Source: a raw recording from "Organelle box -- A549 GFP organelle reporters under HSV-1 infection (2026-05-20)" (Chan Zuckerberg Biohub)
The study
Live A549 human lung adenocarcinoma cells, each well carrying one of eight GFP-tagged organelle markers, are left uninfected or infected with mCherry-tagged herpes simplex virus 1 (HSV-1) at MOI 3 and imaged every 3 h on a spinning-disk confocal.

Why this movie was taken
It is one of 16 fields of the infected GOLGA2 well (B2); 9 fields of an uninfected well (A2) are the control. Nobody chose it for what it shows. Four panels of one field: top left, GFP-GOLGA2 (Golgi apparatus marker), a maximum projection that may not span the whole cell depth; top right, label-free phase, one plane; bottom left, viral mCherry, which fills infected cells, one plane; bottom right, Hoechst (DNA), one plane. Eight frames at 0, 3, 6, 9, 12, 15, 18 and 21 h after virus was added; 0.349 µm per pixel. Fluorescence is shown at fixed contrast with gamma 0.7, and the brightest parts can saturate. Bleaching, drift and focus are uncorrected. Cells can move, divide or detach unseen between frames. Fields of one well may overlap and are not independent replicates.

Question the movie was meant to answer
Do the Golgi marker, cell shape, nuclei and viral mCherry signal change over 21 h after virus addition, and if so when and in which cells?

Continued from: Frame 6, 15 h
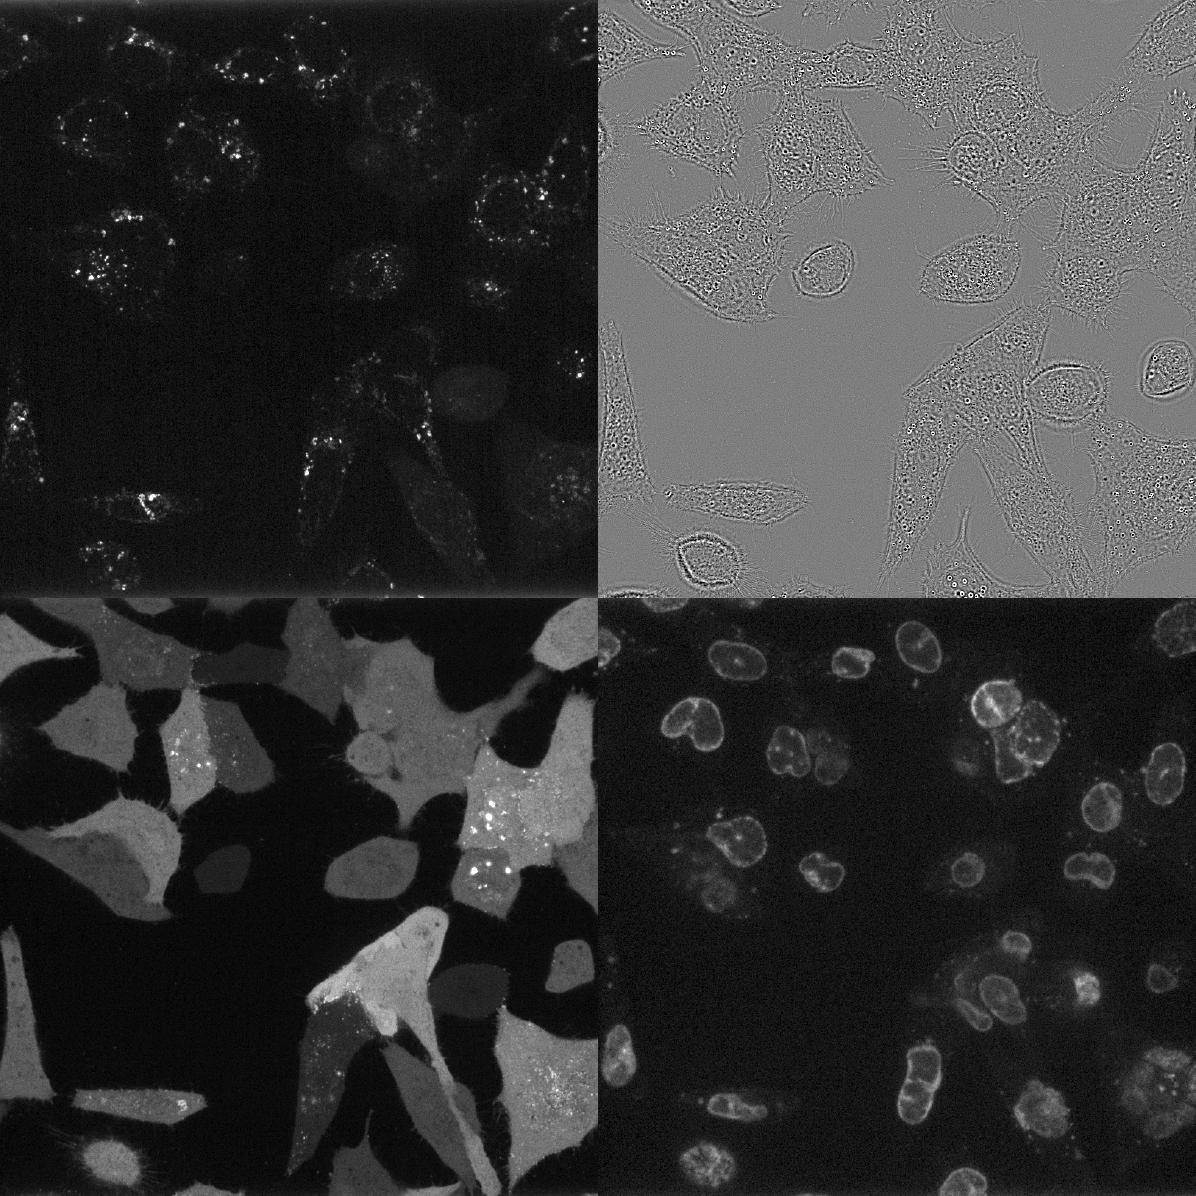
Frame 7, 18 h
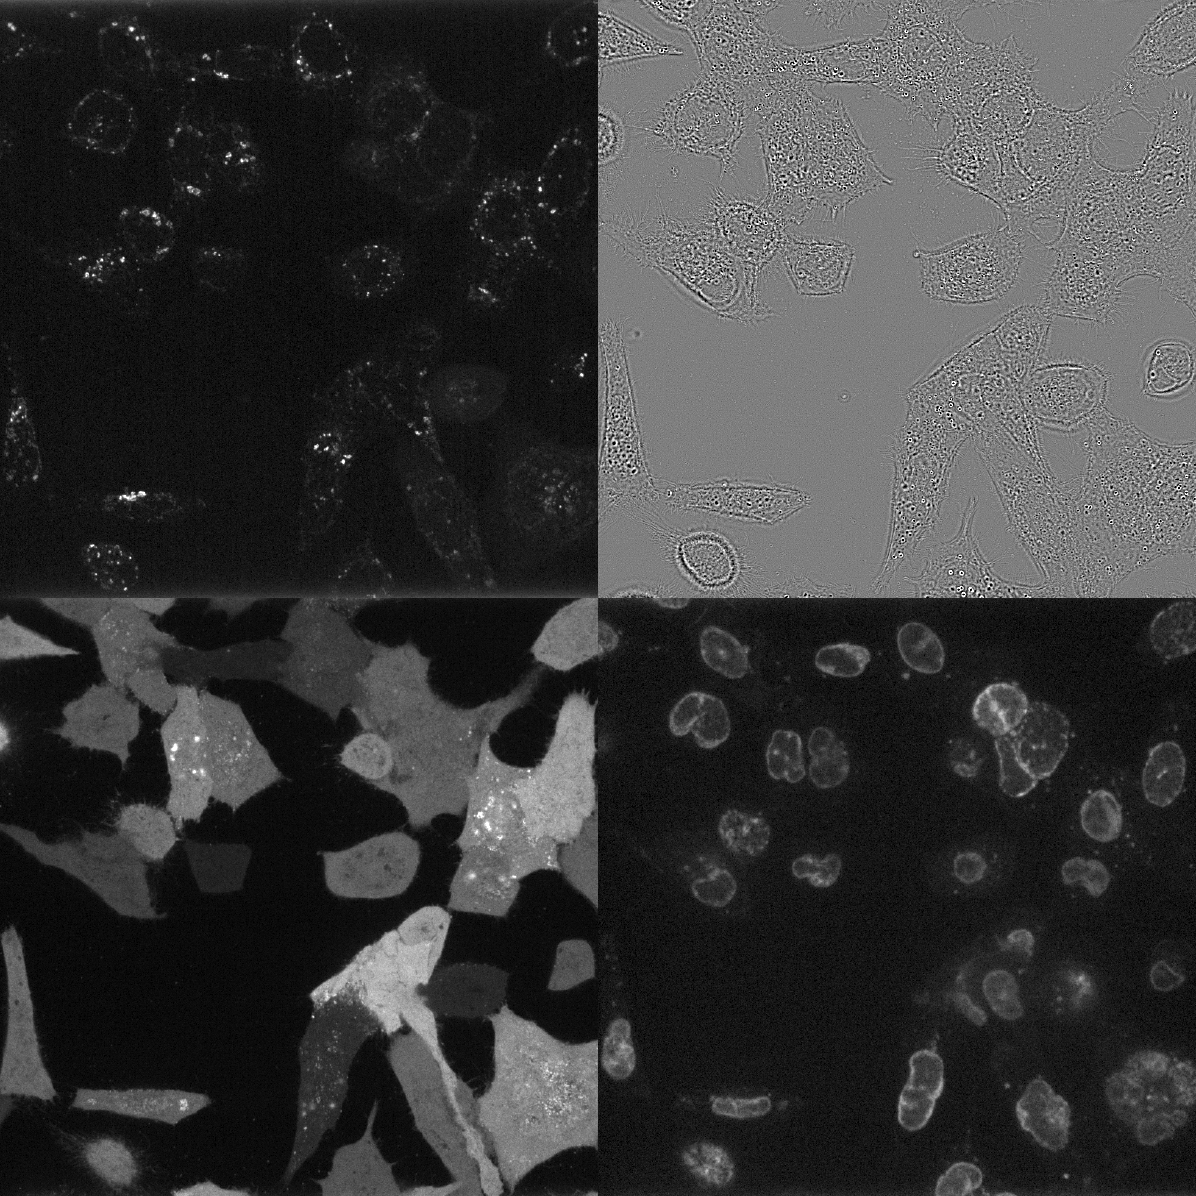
Infection is pushing cells in different directions: some contract while others stay spread. In the left pair, the brighter cell has pulled in to a small rounded body over retraction fibres and its Hoechst has broken from a rim into clumps, much as the lowest left cell did at 15 h. Its dimmer partner remains extended, so collapse is set cell by cell. The bright left-edge cell is now clearly a rounded body at the field edge, and the lowest left cell is still attached.

In the upper island, the dim neighbour of the punctate cell has brightened to about 70% of it, and their nuclei lie side by side. A clear mCherry step remains, so rising expression in two separate cells is the simpler reading. The right-hand punctate cell and its right-edge neighbour, nearly equal at 15 h, are distinguishable again because the neighbour is now brighter; this argues that equal reporter alone does not prove fusion. The small cell against the shared territory is now brighter than it, behind a sharp edge, which favours independent expression.

GOLGA2 fragments ring more nuclei, including the contracted cell's, so flattening alone does not explain that arrangement. The small angular cell has respread with mCherry still low, again showing reversible rounding.

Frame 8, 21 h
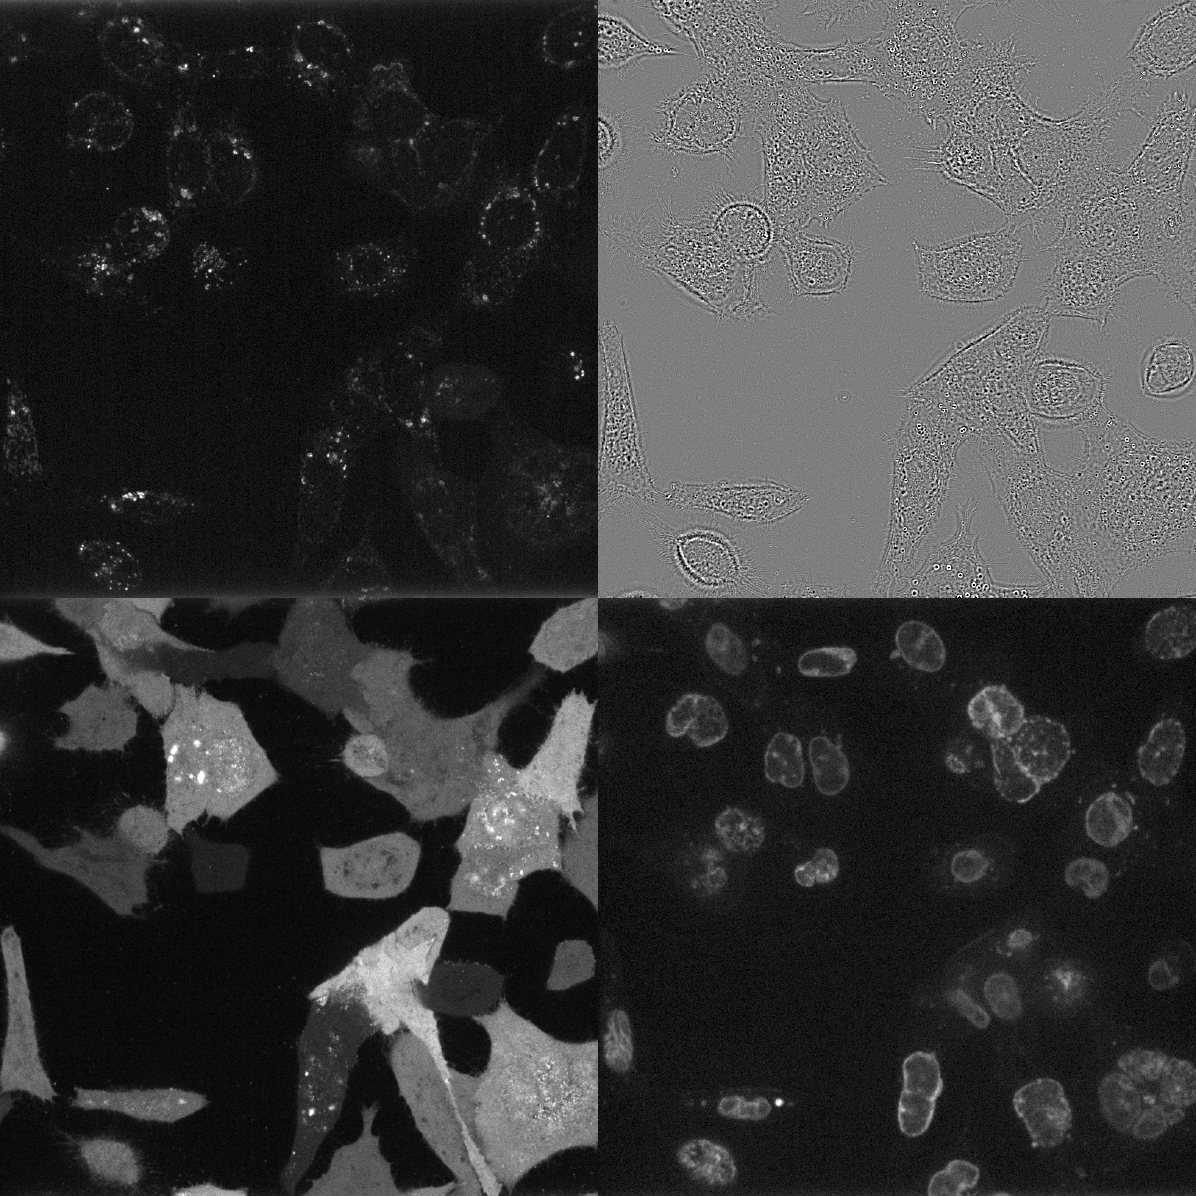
Viral gene expression is still rising in late cells, while the Golgi stays dispersed. In the upper-island pair, the border between the punctate cell and its neighbour has disappeared and mCherry is even across one outline holding both nuclei. Fusion would do this. However, the neighbour gained about as much mCherry as in the previous interval and the final level exceeds both earlier ones, so mixing alone cannot explain it and independent catching-up remains possible. On the right, the brighter edge neighbour has partly drawn away from the punctate cell behind a sharp boundary, so their earlier match at 15 h was probably overlap. The small cell against the older shared territory also keeps a sharp edge.

The left pair's dimmer partner remains spread. Its nucleus shows faint clumps instead of a rim, but it was also indistinct at 12 and 15 h, so focal plane explains this as well as chromatin breakdown. The contracted cell stays attached.

GOLGA2 forms a clearer perinuclear ring in the right-hand punctate cell, while the small angular cell gains many puncta with mCherry still low. Total GOLGA2 signal is roughly half its starting level, a loss not seen in uninfected fields, so marker is probably lost or diluted as well as rearranged. The Golgi has not visibly reassembled in most cells, and the lower spindle-shaped cell keeps coarse clusters. Most infected cells remain attached.

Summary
The Golgi ribbon normally sits beside the nucleus, held by microtubules, dynein and matrix proteins such as GOLGA2. HSV-1 replicates DNA in the nucleus and, in other work, routes glycoproteins through the Golgi. At 0 h most cells held compact GOLGA2 clusters and evenly textured chromatin. By 3 h a few showed faint mCherry and Hoechst rims, and many had begun to retract. At 6 h about a dozen expressed mCherry clearly, the upper island had broken into narrowed or rounded cells, and some Golgi had fragmented; the central oval cell lost nearly all its bright GOLGA2 before mCherry was detectable. By 9–12 h mCherry reached nearly every cell, chromatin lay in thin rims in most, probably displaced by replication compartments, and puncta replaced most compact Golgi. Many cells respread. From 15 h GOLGA2 fragments increasingly ringed nuclei, and several cells collapsed: the lowest left and a left-edge cell by 15 h and one of the left pair by 18 h. At 21 h most cells remained attached, without recovered ribbons.

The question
Largely answered. All four features change. mCherry is absent at 0 h, faint in a few cells at 3 h, clear in about a dozen at 6 h and nearly universal by 12 h, with late starters still rising at 21 h. Nuclear rims appear in early mCherry cells at 3–6 h and in most nuclei by 9–12 h. Golgi breakup begins by 6 h in some cells, including several with mCherry at or barely above background that later turned positive, and is widespread by 12 h; total GOLGA2 signal roughly halves by 21 h. Shape retracts at 3–6 h, then partly recovers. Two uninfected fields examined keep mostly compact Golgi and largely rimless nuclei, hold their GOLGA2 signal and spread to near confluence, and two other infected fields repeat the Golgi, nuclear and mCherry changes. The changes therefore track infection, though only one well represents each condition. Reporter brightness does not time Golgi loss. Focus is uncorrected, part of the Hoechst dimming also occurs without virus, and 3 h gaps blur the order of events.

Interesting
1. Cell fusion with nuclear clustering. In the upper-right territory three nuclei came to share one uniform mCherry outline from 9 h and were touching by 12 h; the lower-right cell packed several separate nuclei into a rosette. This suggests syncytium formation. Fairly confident for the first, less for the second, which could have been multinucleate already. The upper-island pair is uncertain, because another pair matched in mCherry at 15 h and then became distinct again. Test with membrane dye, faster imaging and fusion-blocking antibody.

2. Perinuclear ring of Golgi fragments. Fragments gather around the nucleus instead of scattering evenly. In infected fibroblasts microtubules detach from the centrosome and bundle around the juxtanuclear region as the Golgi fragments [PMC7948757], which could guide them. The pattern is clear in several cells; the mechanism is a guess. Test by co-imaging tubulin and a trans-Golgi marker, with nocodazole.

3. Golgi loss ahead of the reporter. The oval cell's GOLGA2 crescent nearly vanished by 6 h, yet its mCherry was only barely detectable at 9 h. Early viral proteins made before much mCherry, or a response to neighbours, could cause it. The order is clear in this cell, apart from a possible shift in depth. Test with an immediate-early reporter and full-depth stacks.

4. Reversible retraction. Cells rounded at 6 h, many without clear mCherry, had respread by 12 h despite infection; uninfected fields showed no such wave. Entry signalling, early viral effects or the inoculum could cause it. The reversal is clear, the cause uncertain. Compare mock inoculum, UV-inactivated and live virus, tracking focal adhesions.

